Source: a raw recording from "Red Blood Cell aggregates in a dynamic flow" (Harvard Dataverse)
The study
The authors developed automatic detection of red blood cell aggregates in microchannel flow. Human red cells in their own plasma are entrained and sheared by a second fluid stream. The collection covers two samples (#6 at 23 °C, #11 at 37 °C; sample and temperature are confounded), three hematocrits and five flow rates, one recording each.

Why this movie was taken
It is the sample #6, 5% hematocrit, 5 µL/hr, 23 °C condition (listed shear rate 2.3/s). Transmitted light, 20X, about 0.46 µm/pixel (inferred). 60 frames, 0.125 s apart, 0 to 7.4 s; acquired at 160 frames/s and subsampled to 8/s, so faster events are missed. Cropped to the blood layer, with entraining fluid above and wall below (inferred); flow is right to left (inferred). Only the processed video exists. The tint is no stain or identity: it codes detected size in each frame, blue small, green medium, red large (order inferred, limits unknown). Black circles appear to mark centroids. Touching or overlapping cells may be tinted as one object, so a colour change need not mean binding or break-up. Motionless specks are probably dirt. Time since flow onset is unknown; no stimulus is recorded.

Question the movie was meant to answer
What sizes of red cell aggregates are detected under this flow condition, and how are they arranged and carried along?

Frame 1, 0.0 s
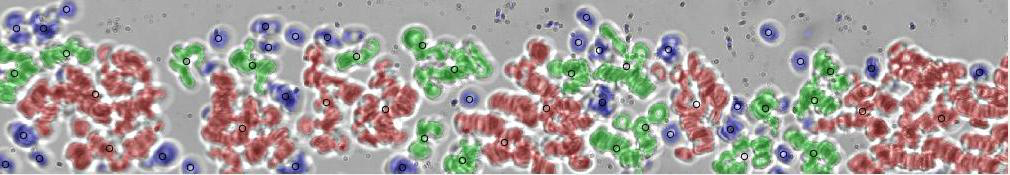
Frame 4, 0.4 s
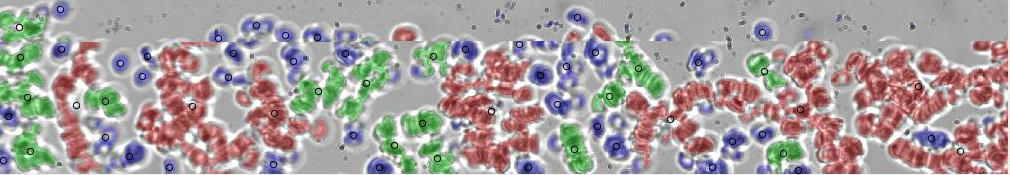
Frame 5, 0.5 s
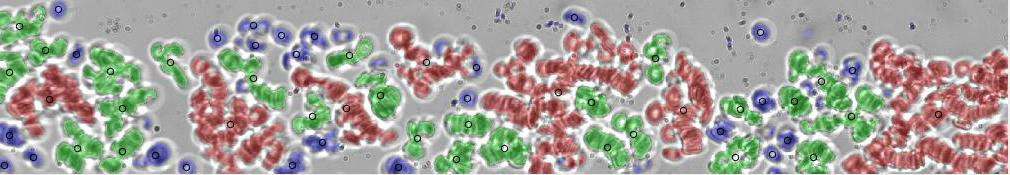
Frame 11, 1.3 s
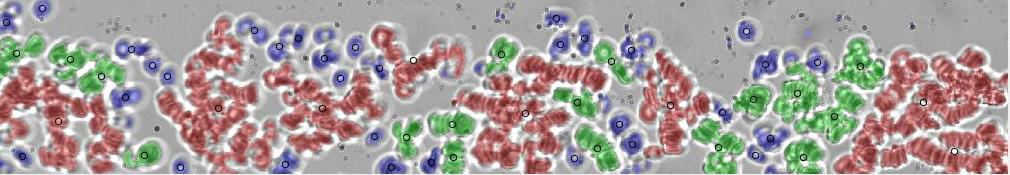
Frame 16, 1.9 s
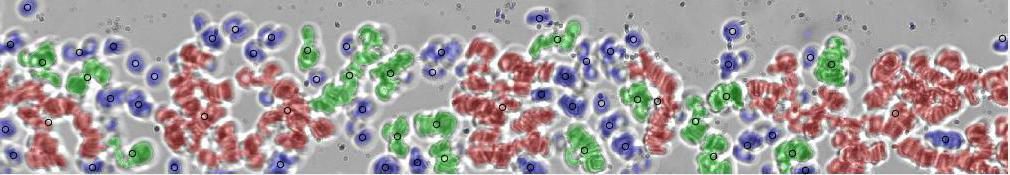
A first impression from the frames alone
The outermost lone cells are among the slowest objects, and the rouleaux beneath them overtake them. Seen: lone cells farthest from the wall can be followed for most of the movie (the downstream one until it leaves near 2.9 s). Rough positions give about 8-11 µm/s for all three, although their distances from the wall differ. The thick banded rouleau just wallward of one of them travels at about 25 µm/s and slides from upstream of it to beneath it between 5.3 and 7.0 s. The dense border sped up by more than half during the recording, but these cells gained only perhaps 15-30%. Established: if the neighbouring stream drags the layer, the outermost cells at one depth should be fastest. Inference: these cells probably lie near the channel floor or roof. The notes raise depth for single cases, but here it looks like a consistent population with its own speed. Part of the 'single cell' class may then be cells out of reach of aggregates by depth, rather than cells that were stripped or failed to adhere. That would change how the border row of singles is read.

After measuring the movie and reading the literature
Some outermost lone red cells lag the clumps
Three lone red blood cells at the outer edge of a flowing blood layer moved at 10-13 micrometres per second, about half the 24 of a nearby clump; different depths are the likely reason, but that was seen directly only once, in a sister movie where one cell passed straight across another.

Blood flows along one side of this channel while buffer flows along the other and drags it. In a single plane, cells nearest the buffer should travel fastest. The first reader noticed that some do not.

The file first needed repair: several frames are duplicated or displaced and four true frames are missing. After re-ordering and removing static dirt, 3 of 3 named lone cells are slow: 11.3, 13.4 and 10.1 µm/s. One banded rouleau beside one of them travels at 24.4 µm/s and draws level. Aggregates in the layer sped up by 53%, the two long-tracked lone cells by 11-18%. So the observation stands. It is narrower than stated: other outer singles reach 20 µm/s, singles and aggregates at matched distance from the wall do not differ significantly, no separate slow group is resolved, and cells by the side wall are slower still.

The proposed cause, depth, did not pass its direct tests in this movie. No faster single passed across a slower one in 134 tracks. Focus does not predict speed, and the mid cell is sharp-edged. The rouleau and lone cell run side by side, so their contrast alone does not prove different heights.

The support comes from sister movies. At 10% hematocrit and the same pump setting, slow (about 6-21 µm/s) and fast (54-100 µm/s) objects share the outer band. In one event a cell at 68 µm/s reaches one at 13.5, coincides with it and leaves ahead, which is hard to explain unless they lie at different heights. At 5% hematocrit and 10 µL/hr, one soft-haloed outer cell moves at 12.9 µm/s beside objects at 70-114, although focus and speed do not correlate overall there. A third movie has one slow outer cell crossed by faster tracks; the fourth is too fast to test.

The image is a projection through 60 µm with a 4 µm depth of field, so projection itself can make objects at different heights seem to share one layer. That is the favoured explanation, not a discovery about the cells. For the three named cells I put it at about 65%; faster, denser blood arriving upstream is the main rival. Floor or roof, and why cells sit there, are untested.

Depth mixing of speeds is known, and the same group reports aggregates overlapping in different planes. What is left is modest: a few individually tracked outer cells that lag, and a caution that some "single cells" at the border may not share the aggregates' plane. The linked 2017 paper could not be read.

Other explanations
(a) Local variation along the channel: the upstream layer is denser and faster and the whole layer gained 53%. Could explain part or much of the main-movie contrast; cannot explain the pass-through. About 25% as the main cause for the named cells.
(b) Speed falling toward the buffer at one depth: fast and slow singles share the same y in 10H Q5, against it there; in the main movie not excluded directly. About 5%.
(c) Drag or adhesion at the glass: motion is smooth over seconds, and slow cells in 10H Q5 vary gradually (about 11, 19, 12 µm/s). Firm adhesion unlikely; gliding close to the floor is itself a depth effect. About 5% as a separate cause.
(d) Mis-ordered frames or wrong time base: excluded for the contrast, since compared speeds come from the same repaired frames; absolute µm/s stay uncertain.
(e) Tracking of static dirt: happened in a check for lone cells seeded in frame 1 and was removed. Excluded.
(f) Identity swap at the pass-through: unlikely, because both cells keep speed and appearance on either side (pale wide halo, darker cell), but it is one event at 8 frames/s.

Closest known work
PMC6053157 (opened in part), the nearest: same rig; notes objects in different planes and overlap as a sizing problem. Left as new: individual speeds showing that some outer lone cells lag the aggregates.
PMC3447936 (opened, passages): slow out-of-focus near-wall cells make red-cell PIV underestimate flow by up to 50%. Same mechanism; chick vessels, averaged correlation, no two-fluid border.
PMC4065105 (opened, passages): red cells are imaged through the whole channel depth and PIV is corrected for out-of-plane effects. Averaged, bifurcating channel.
PMC8539585 (abstract only, not opened): particle distribution by height in a square channel.

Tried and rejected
Pass-through search: 0 events in 134 main-movie tracks, 1 in 15 tracks of 10H Q5. Focus against speed: main rho 0.12, p=0.37, n=54; for y<50 after removing the time trend, edge gradient rho 0.17, p=0.30, halo peak 0.28, p=0.08; one soft-edged single was fast (gradient 14.2 at 19.6 µm/s). 5H Q10 overall rho -0.002, p=0.99, n=23. Size class at matched y: no significant difference. Sheared-kymograph spectrum: one peak per band in the main movie (3.5, 4.0, 4.5 px/frame), so no separate slow class; several peaks in 10H Q5. First tracking run locked onto dirt. Strict aggregate windows gave too few tracks. 15H Q10 not trackable.

